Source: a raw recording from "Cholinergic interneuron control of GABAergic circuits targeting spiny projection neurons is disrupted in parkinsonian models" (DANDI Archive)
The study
Cholinergic interneurons release acetylcholine in the striatum, where it acts on GABAergic interneurons that regulate spiny projection neurons. The authors compare this circuit in control mice and mouse models of Parkinson's disease.

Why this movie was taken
It is one of many repeated trials using electrical stimulation to examine acetylcholine signals in both groups. This is a Parkinson's-model male C57BL/6 mouse (mouse 1, slice 4, field 4, trial 1); metadata keywords include dopamine depletion, but the exact model is not specified. A live 280 µm sagittal slice was imaged by two-photon microscopy (920 nm) with GRAB-ACh3.0, a membrane sensor that brightens when it binds extracellular acetylcholine. Left: fluorescence, fixed contrast. Right: dF/F against the 3 s before the pulse, from -20% (black) to +150% (white). The disc is 50 µm across; black corners and central dot are unscanned. The clip has 209 frames over 0-10.69 s, about 0.05 s apart. One electrical pulse is logged at 4.95 s, from a bipolar electrode outside the field. Frames are smoothed over three time points and in space, so onset is slightly blurred; fine flicker is photon noise. Motion and bleaching are uncorrected. No cell or structure is labelled.

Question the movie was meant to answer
Does the acetylcholine sensor signal change around a single electrical pulse and, if so, when, where in the field and for how long?

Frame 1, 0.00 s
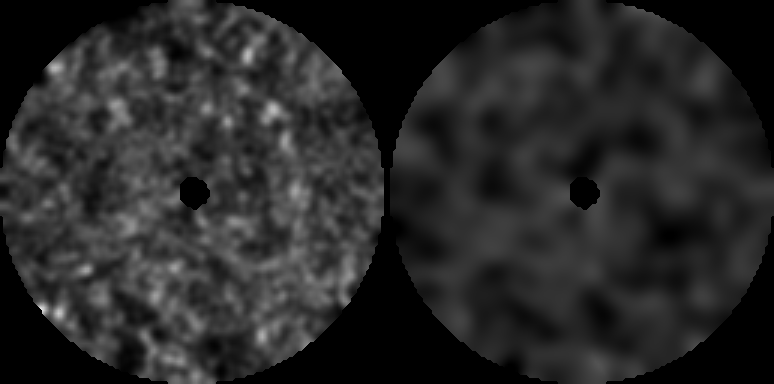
This patch of striatal neuropil, 50 µm across, is at rest nearly five seconds before the pulse. Cholinergic interneurons make up only about 1-2% of striatal neurons, but their dense axons reach most of the tissue. In other slice work they often fire spontaneously at a few spikes per second, and acetylcholinesterase clears the released acetylcholine quickly. The transmitter excites some GABAergic interneurons through nicotinic receptors, and these in turn inhibit spiny projection neurons. Muscarinic autoreceptors and dopamine D2 receptors normally restrain release, so dopamine depletion could alter this control. The pulse should excite cholinergic axons directly, and perhaps also glutamatergic inputs that drive these interneurons.

GRAB-ACh3.0, built on a muscarinic receptor, sits in the membranes of cells that express it and reports acetylcholine reaching their surface. Its fine, grainy fluorescence fits a mesh of thin processes, with no cell body clearly outlined; the darker gaps may be somata, vessels or unlabelled processes. The dF/F stays low and patchy around baseline, with no organised hotspot, and much of the mottling is probably photon noise. The sensor therefore shows no obvious release event now. Because dF/F is relative, this does not mean acetylcholine is absent: steady tonic release would be hidden within the baseline.

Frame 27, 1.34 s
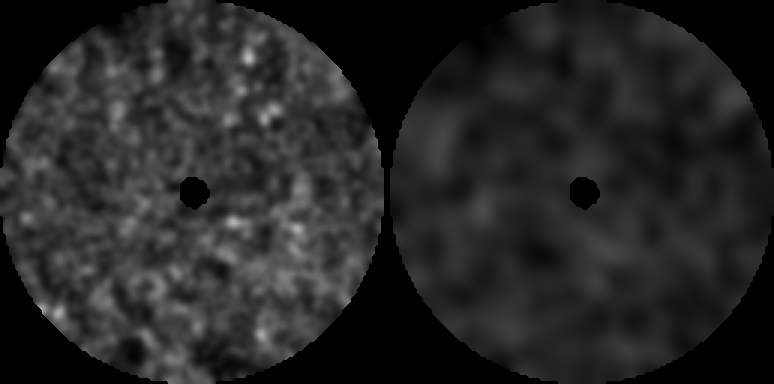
The acetylcholine sensor shows no release event, and the tissue stays near its resting level with the pulse still more than three seconds away. Faint dF/F patches, such as the one near the edge at 1.34 s, come and go in different places. They keep their identity no longer than the three-point smoothing alone would impose, about 0.15 s, so they are best explained by photon noise, although brief, weak local release cannot be excluded.

The brighter grains and dark gaps in the raw fluorescence keep their positions, so the same membranes are being sampled without drift. If cholinergic interneurons are firing here, their spikes are probably too unsynchronised, and their acetylcholine too quickly hydrolysed, to lift the whole field together. The field average does sag by about two percentage points, smoothly and everywhere, which looks more like bleaching or settling of the sensor than a fall in acetylcholine. There is no large, field-wide spontaneous release in this interval, but tonic acetylcholine is not measured.

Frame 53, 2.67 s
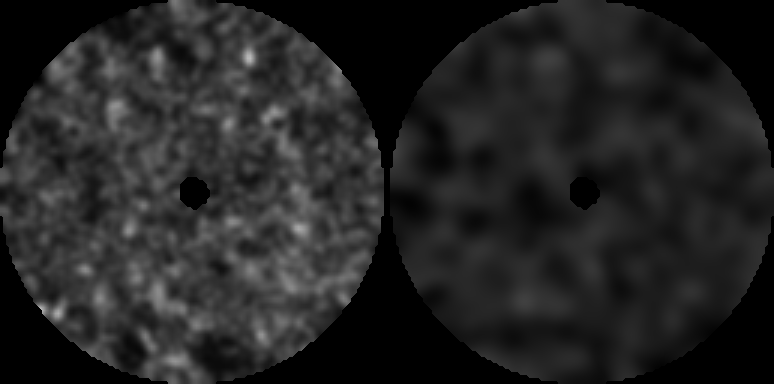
The acetylcholine sensor remains at rest, with no sustained or field-wide rise more than two seconds before the pulse. The closest thing to a local event is a faint dF/F patch in the neuropil beside the unscanned centre, at 1.80 and 2.00 s, which is gone by 2.21 s. It is no stronger than patches elsewhere, so noise is the likelier explanation, although a small release from a few spontaneously active varicosities cannot be ruled out.

From about 1.95 s the tissue is inside the window that defines the dF/F baseline, so an average near zero is now partly built in. The level before that window is more informative: the whole field has slid smoothly from about +5% at the start to about +1%. Mild bleaching or settling of the sensor would do this; a slow fall in tonic acetylcholine could too, but nothing here separates them. There is no abrupt change, so release and breakdown by acetylcholinesterase are probably near balance, while the tonic level itself stays unknown.

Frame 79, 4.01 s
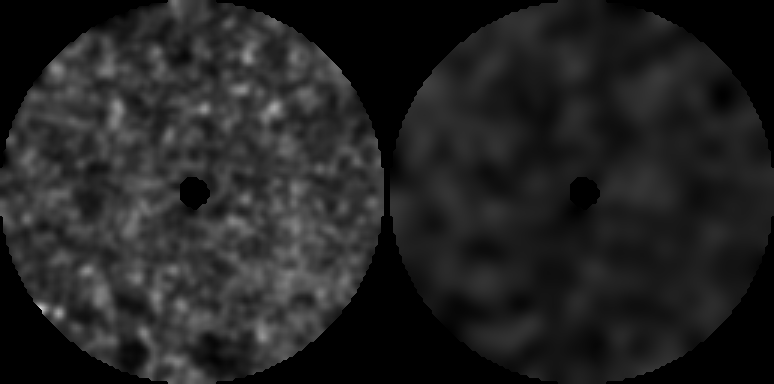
The acetylcholine sensor stays at rest, with no sustained or field-wide rise up to about one second before the pulse. The faintly higher dF/F in the neuropil near the rim at 3.34 s is less distinct and differently shaped at 3.55 s, and gone by 3.80 s. It is no stronger than patches elsewhere, so it is probably noise rather than release from a few varicosities.

Two dark gaps near the rim keep their place throughout, so the same membranes are still being sampled. One is about 4 µm across and the other roughly 5 by 7 µm, smaller than a typical spiny projection neuron soma, and they could be the edges of somata cut by the optical plane, large unlabelled dendrites or capillaries.

Any spontaneous cholinergic firing still produces no resolvable transient here. A large, shared rise time-locked to the pulse would therefore stand out clearly from this resting behaviour, although tonic acetylcholine remains unmeasured.

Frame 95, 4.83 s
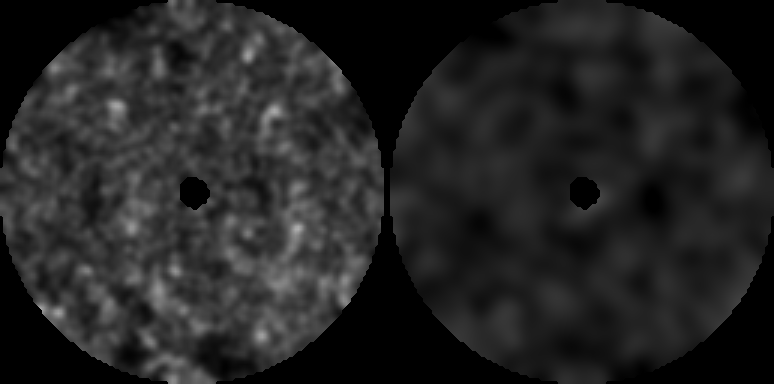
The acetylcholine sensor is still at rest about 0.12 s before the pulse, with no build-up or field-wide rise. A small, slightly higher dF/F patch in the neuropil near the unscanned centre at 4.16 s is gone by 4.27 s, faster than this sensor would be expected to release its ligand, so noise is again the likelier cause. Faint patches beside the centre at 4.57 and 4.83 s differ in shape and are no stronger than the flicker elsewhere.

The 4.83 s sample, even with its three-point smoothing, should contain no signal from after the pulse, so it serves as a last resting reference. The bright grains and the dark gaps near the rim hold their places, so a sudden rise in the next samples could not easily be blamed on drift already under way. Any cholinergic firing here is probably still too sparse or unsynchronised to resolve; a pulse that recruits many axons together would remove that limit.

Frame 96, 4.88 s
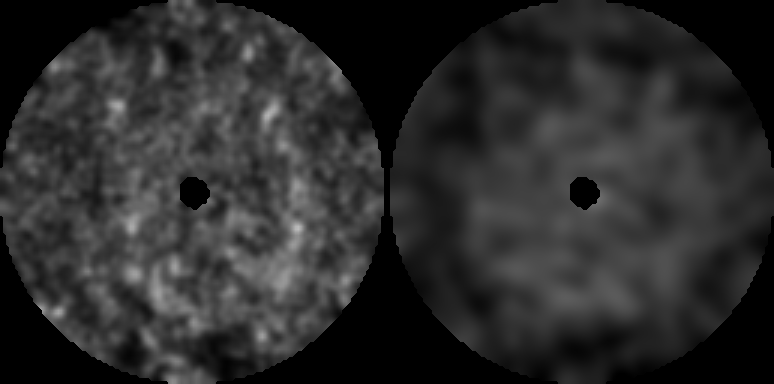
The acetylcholine sensor now begins to brighten together across the central neuropil, to roughly +20-25% dF/F, while the outer ring stays at rest. This is the first change broader and more coherent than the earlier flicker. Although 4.88 s precedes the logged pulse at 4.95 s, three-point smoothing draws in a quarter of the next sample, so the tissue is showing the start of the evoked response, not release in anticipation of it.

The pulse probably fires many cholinergic axons at once, so acetylcholine from numerous varicosities reaches sensor-bearing membranes faster than acetylcholinesterase removes it. The central pattern need not mean a central release site: if the scan spirals inward, the rim in that next sample would have been read before the pulse and the centre after it.

The fine grains also begin to slip, by about 0.2 µm in this smoothed sample, so the slice or the scan probably jolts with the pulse. A sideways slip can rearrange local bright and dark spots, but it cannot lift a whole region together, so the broad rise still reads as acetylcholine.

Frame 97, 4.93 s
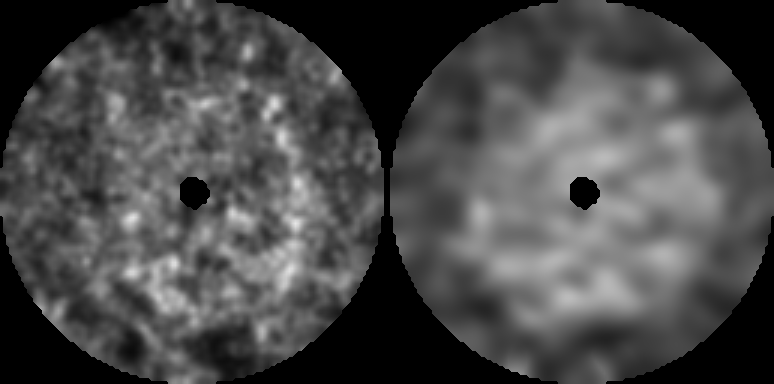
Acetylcholine is now flooding much of this neuropil, as expected if the pulse fired many cholinergic axons nearly together. The sensor's central dF/F has roughly tripled in one displayed sample to about +75%. That ramp is mostly smoothing: a quarter-weighted share of +20-25% at 4.88 s already implies that the centre reached some +90-100% within its first post-pulse sample. A single-sample electrical artefact would only have doubled, so sustained sensor binding is the better explanation.

The outer neuropil has also begun to respond, at about +25-30%, matching the centre's level one sample earlier. That lag fits a scan running inward better than outward spread from a central source: acetylcholine diffusing many micrometres would be slowed and diluted, and exposed to acetylcholinesterase. Scattered release from local varicosities is likelier.

The whole grain pattern has slipped about 0.7 µm away from the lower rim, so the membranes are not compared exactly with their own baseline. Stronger patches near +100% may reflect varicosity density or sensor expression, but this slip and noise also shape them. Direct axonal recruitment and glutamate-driven firing cannot be separated here.

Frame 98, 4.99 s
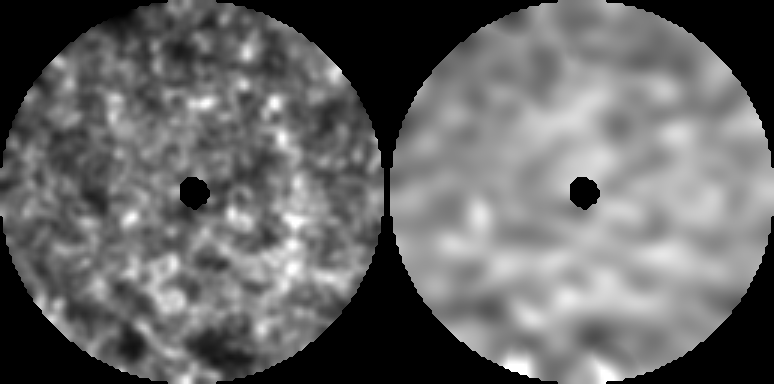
Acetylcholine now occupies the sensor across essentially the whole 50 µm of neuropil, as expected if release comes from many varicosities at once. The outer neuropil has changed most, climbing from about +25-30% to roughly +75% dF/F. The centre has risen less, from about +75% to about +95%, so the early centre-to-rim difference has mostly closed in one sample. Diffusion could cover several micrometres in this time; in one model, acetylcholine 5 µm from a release site peaks about 30 ms after release, already greatly diluted (PMC8878708). Outward spread from a central source should therefore leave a steep gradient. An inward scan catching a near-simultaneous rise fits better.

The centre's smaller step suggests its fast rise is ending, perhaps because the release burst is over and sensor binding is catching up, though smoothing blurs this.

The tissue slip is now at its largest, about 0.85 µm. The brightest lower-rim spots probably come from bright membranes carried into view from just outside the disc, where no matching baseline exists, and the weaker dark gap is partly displaced too. Three successive higher samples make a brief electrical artefact unlikely.

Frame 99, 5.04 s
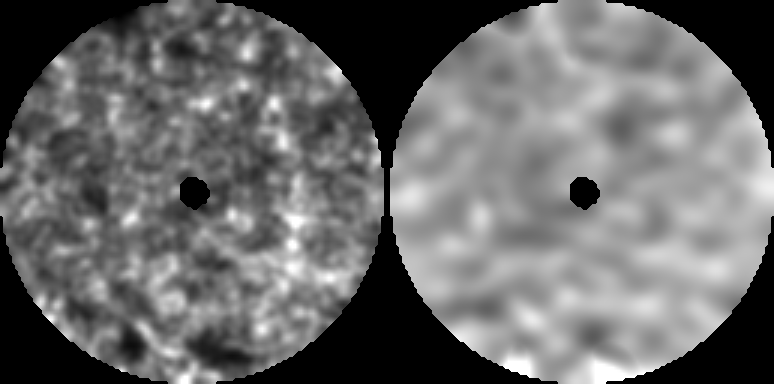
The acetylcholine response is levelling off about 0.1 s after the pulse, as expected if the axons' release burst is over and acetylcholinesterase is now removing transmitter at least as fast as it arrives. The sensor's broad rise has stopped, at a field average of about +87% dF/F: the central neuropil eases from about +95% to roughly +80%, while much of the outer neuropil still climbs, to about +85-90%. The central fall is small, so it marks a probable turning point, not established decay. If GRAB-ACh3.0 unbinds slowly, free acetylcholine may already be falling faster than the signal.

A centre that peaks before the rim again fits an inward scan reading the rim earlier in each sweep, although some outward diffusion cannot be excluded. Several stronger patches in the lower neuropil keep their places, perhaps reflecting local varicosity or sensor density, but overlapping smoothing windows favour such persistence, and the tissue is still displaced by about 0.8 µm, which sharpens bright and dark spots beside the gaps.

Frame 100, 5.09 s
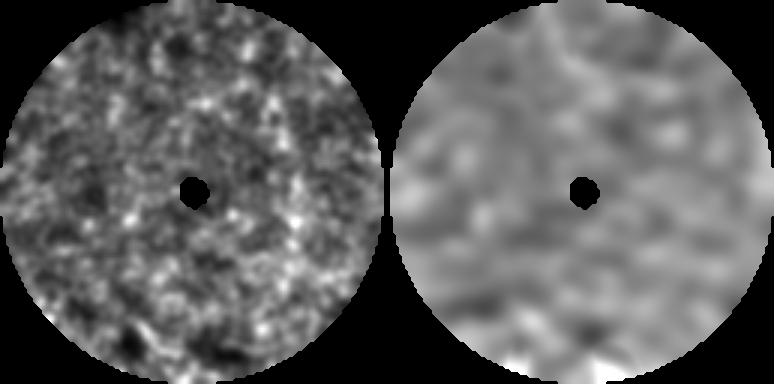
Acetylcholine is now being cleared faster than it is supplied across the whole patch, about 0.15 s after the pulse. The sensor's dF/F falls to roughly +65-70% in the central neuropil and about +70-75% in much of the outer neuropil, which had still been climbing one sample earlier. This shared fall supports the turning point suggested at 5.04 s, and its first step is smaller than the steepest steps of the rise. That asymmetry fits a brief, synchronised release burst followed by acetylcholinesterase breakdown and diffusion, with unbinding from GRAB-ACh3.0 probably stretching the visible decay.

The neuropil dims broadly, with no moving front, as expected if clearance acts throughout the tissue. Several stronger patches weaken in place, so local varicosity or sensor density may shape them, although shared smoothing also preserves them. The lower rim spots stay at the display ceiling, probably because the slice is still displaced by about three-quarters of a micrometre and bright membranes now lie where the baseline was dim. Bleaching is unlikely to explain so abrupt a reversal after a stable rest.

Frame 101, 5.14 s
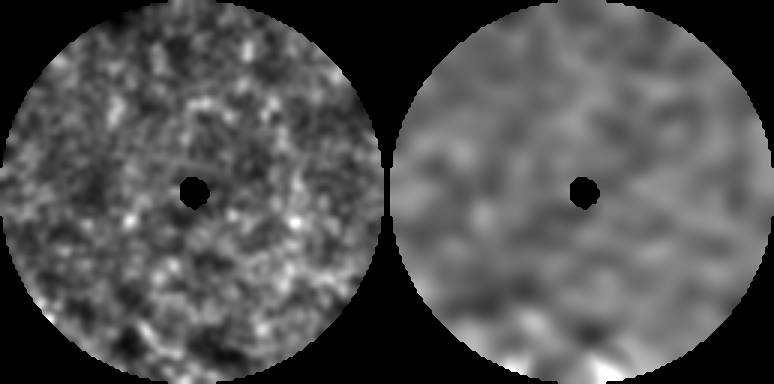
Acetylcholine is still being lost across the whole patch about 0.2 s after the pulse, with no sign of a second release burst. The sensor falls again, to roughly +53-58% dF/F in the central neuropil and +54-60% in much of the outer neuropil, about two-thirds of the field's peak. This sample's smoothing window no longer overlaps the one at 4.99 s, so the decline is real.

Centre and rim dim by similar amounts without a moving front, so breakdown by acetylcholinesterase throughout the tissue, with local diffusion, remains the best explanation. Unbinding from GRAB-ACh3.0 probably makes free acetylcholine fall faster than the signal shows. Muscarinic autoreceptors may also be limiting further release, though in dopamine-depleted rodents their M4 signalling is reported to be weakened (PMC6587740), and this trace cannot show either.

The lower rim spots stay at the display ceiling as their surroundings fade. The tissue there remains shifted by about 0.7 µm, so displaced bright membranes explain them better than slower local clearance.

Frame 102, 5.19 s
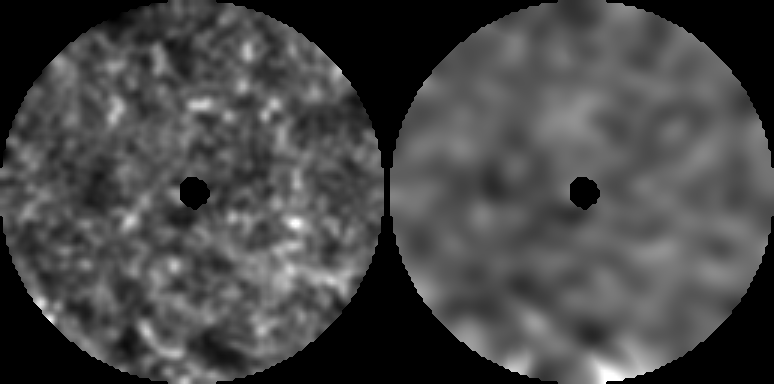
Acetylcholine continues to clear from the whole patch about 0.25 s after the pulse, with no second release. The sensor drops to roughly +39-44% dF/F in the central neuropil and +43-47% in much of the outer neuropil, half its peak. Centre and rim still dim together, as expected if acetylcholinesterase acts throughout the tissue.

The sensor has lost about half its signal in roughly 0.15 s since 5.04 s, so ligand must be leaving it at least that fast here, with a time constant near 0.2 s. A local release should therefore still have faded over several samples, which the pre-pulse patches did not do. Free acetylcholine has probably fallen further still, so nearby nicotinic receptors may have seen a shorter pulse than this trace.

The pattern of stronger and weaker neuropil still resembles that at 5.04 s, although the two samples share no raw data. Once the 0.7 µm slip is allowed for, local differences in varicosity or sensor density are a likely cause. The brightest rim spot stays near the ceiling, probably because displaced tissue has no matching baseline.

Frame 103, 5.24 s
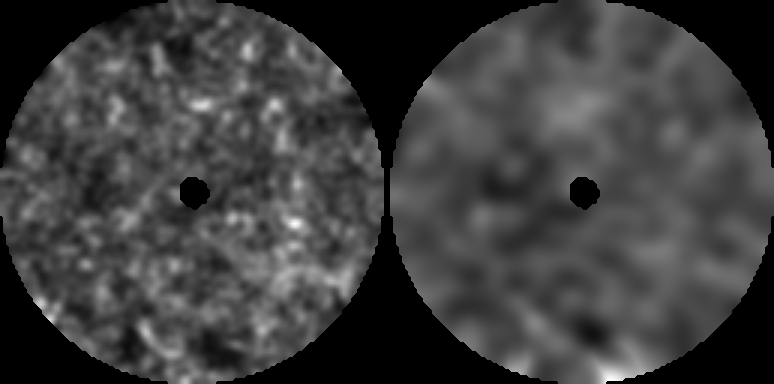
Acetylcholine is still clearing throughout the patch about 0.3 s after the pulse, with no second release. The sensor has fallen to roughly +28-35% dF/F across both the central and the outer neuropil, a little over a third of its peak. The latest step looks slightly smaller than those before it. This would fit a decay that slows as less ligand remains bound, but one smoothed step cannot establish that.

Centre and rim still fade together, so acetylcholinesterase throughout the tissue, with local diffusion, remains the likeliest cause. The remaining signal could be ligand still leaving GRAB-ACh3.0 or a small amount of lingering acetylcholine.

Near the lower rim, a spot at the edge of a dark gap has dropped close to baseline, while the neighbouring rim stays near the ceiling. The grain pattern is still displaced by about 0.65 µm, which would produce just such a bright-dark pair by moving the gap's edge; neither slow clearance nor acetylcholine loss there is needed.

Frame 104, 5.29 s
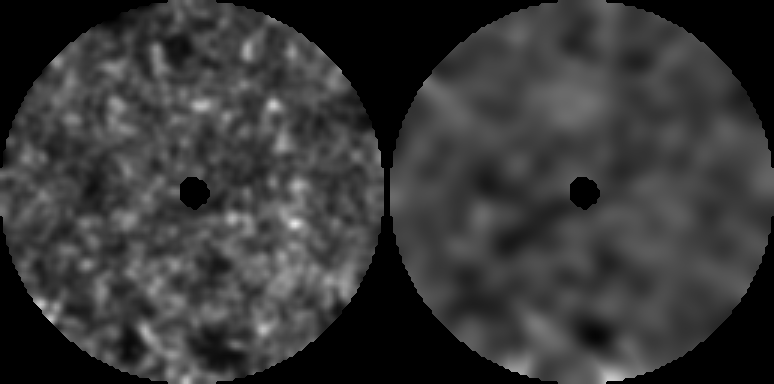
Acetylcholine is still being cleared across the patch about 0.35 s after the pulse, but the sensor's fall is slowing. dF/F now sits near +22-27% in both the central and the outer neuropil, under a third of its peak. The last few central steps have shrunk from about 15 to under 10 percentage points. This strengthens the earlier hint of a roughly exponential decay, with a time constant near 0.2 s, as expected if acetylcholinesterase removes transmitter and the remaining ligand leaves GRAB-ACh3.0. The trace cannot show which sets the pace, but in other striatal slices inhibiting acetylcholinesterase prolonged this sensor's decay (PMC13449880), so breakdown probably contributes.

An area of neuropil about 12 µm from the disc's centre stays near +50%, twice the field average, while fading in place. It stands out whether or not the tissue slip is allowed for, so denser varicosities or slower local clearance could explain it, though noise remains possible.

The dark spot beside the lower gap now falls below baseline as the nearby rim stays bright. This still fits the remaining slip of about 0.6 µm, not acetylcholine depletion.

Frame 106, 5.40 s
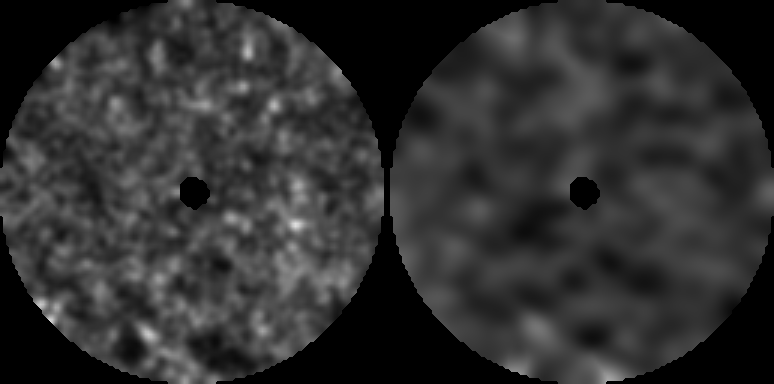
Acetylcholine is mostly cleared from this patch about 0.45 s after the pulse, with no second release. The sensor has eased to roughly +12-17% dF/F across the neuropil, under a fifth of its peak and close to what a decay constant near 0.2 s would predict. Patches near baseline now break up the field, so photon noise is becoming comparable to the response. The remainder could be ligand leaving GRAB-ACh3.0 or a little acetylcholine not yet hydrolysed.

The stronger neuropil patch about 12 µm from the disc's centre, noted at 5.29 s, has dimmed and lost its compact shape, but still sits near +33%, about twice the field average. It is fading only slightly behind its surroundings, which could reflect a larger local response or slower clearance; one site in one trial cannot tell.

Near the lower rim, the bright edge finally weakens while the dark spot beside it returns toward baseline. The grains have crept part of the way home, from about 0.85 to 0.6 µm, so the pair probably eases with the slip, not through separate acetylcholine changes.

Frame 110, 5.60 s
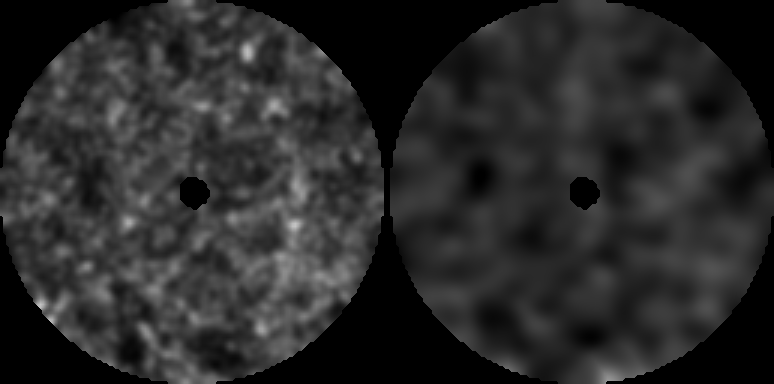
Most acetylcholine released by the pulse has left this neuropil about 0.65 s after stimulation, with no second field-wide release. The sensor has drifted down to roughly +6-10% dF/F, with many areas near baseline. Locally this remainder is no larger than the flicker, but it is shared by the whole field, averaging about +8%, and falls more slowly than a 0.2 s decay would. It could be slow unbinding, lingering acetylcholine or a slight change of focus.

A small spot of neuropil midway between the centre and rim darkens below baseline from 5.50 to 5.60 s, and raw fluorescence is low there too. It lies at the edge of a gap that was already dim before the pulse, so the displaced tissue, with noise, explains it better than local acetylcholine loss; a pause in cholinergic firing should affect more of the field.

At the lower rim, the bright edge and the dark spot beside it persist, and the grains are still displaced by about 0.55 µm. The slip is therefore outlasting most of the acetylcholine signal, which marks it as mechanical, not a product of sensor binding.

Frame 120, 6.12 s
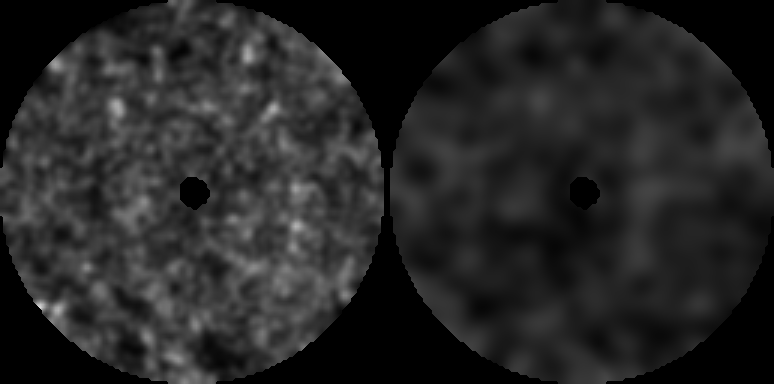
The acetylcholine response has nearly ended, and this neuropil eases toward rest from 5.60 to 6.12 s, about a second after the pulse. Sensor dF/F is mostly about 0 to +10%, with faint patches changing place between samples much as they did before stimulation. The field as a whole still averages about +5%, falling to +3%, so the fast transient leaves a small slow tail. This may be residual binding or acetylcholine, but the displaced tissue is relaxing over the same period and a change of focus could contribute. No second field-wide release appears.

Nor does the sensor fall clearly below baseline across the field. Cholinergic interneurons often pause after a synchronous burst in other preparations, but a pause here could be missed if tonic acetylcholine contributes little to the baseline.

The dark spot midway to the rim is lifting by 5.70 s and then gone, against lasting acetylcholine loss. The lower rim's bright edge is much weaker by 6.12 s, and the dark spot beside it has largely faded, as the grains return to within about 0.3 µm of their original positions.

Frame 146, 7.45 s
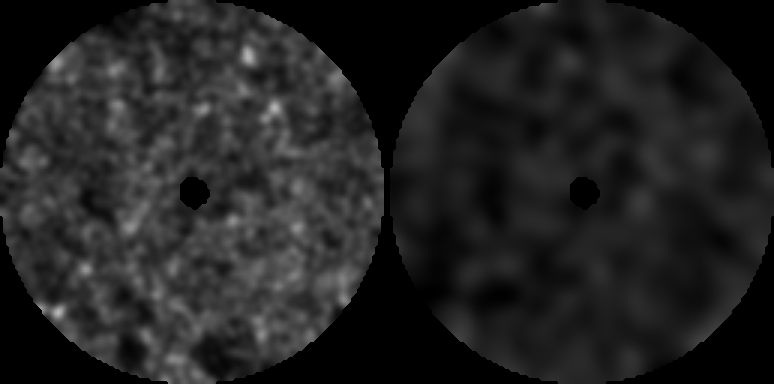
Acetylcholine signalling settles back to rest in this neuropil, with no second field-wide release by 7.45 s, about 2.5 s after the pulse. The sensor's remaining few percent fades until the field averages about 0% dF/F, with scattered spots just below. That slow loss could be residual ligand or transmitter clearing, a focus change reversing as the tissue settles, or bleaching; probably more than one contributes.

A faint patch in the outer neuropil recurs at nearly the same site at 6.32 and 6.58 s and is gone by 6.78 s. Spontaneous release from a few varicosities is possible, but other patches are as strong, so it cannot be separated from noise.

No coordinated rebound follows, although tonic firing may have resumed unseen. A field-wide dip deep or long enough to indicate a cholinergic pause is also absent. The grains and lower-rim gaps have returned to within about 0.1 µm of where they were before the pulse, so the same membranes are again being sampled and lost focus is unlikely to explain the return to rest.

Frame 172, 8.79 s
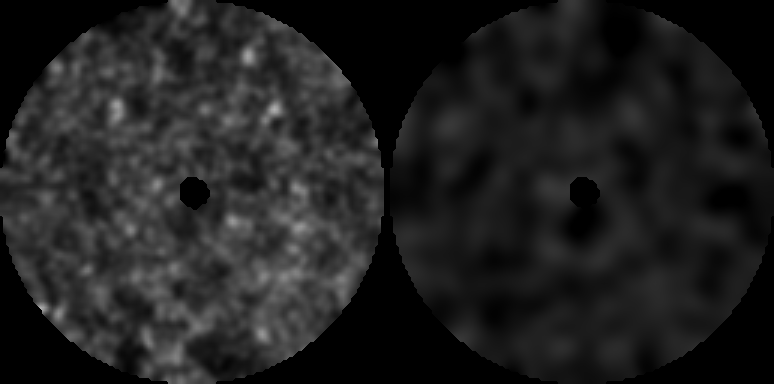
Acetylcholine signalling stays at rest in this neuropil from 7.45 to 8.79 s, nearly four seconds after the pulse, with no second field-wide release, late rebound or abrupt dip. Sensor dF/F slides gently from about -1% to about -4% on average. The slide is shared by the whole field and continues the slow decline already present before the pulse, so mild bleaching explains it better than a fall in tonic acetylcholine.

A faint patch in the neuropil between the centre and rim, at 7.66 and more weakly at 7.91 s, is gone by 8.12 s; a few active varicosities could cause it, but it is no stronger than other flicker. A small dip bordering the unscanned centre recurs with varying strength and is clearest at 8.79 s. Its confinement there suggests a scan-edge effect or noise rather than local acetylcholine loss.

The circuit therefore shows no sustained after-response. Cholinergic axons may be firing tonically and refilling their releasable vesicles, but this sensor trace reveals neither.

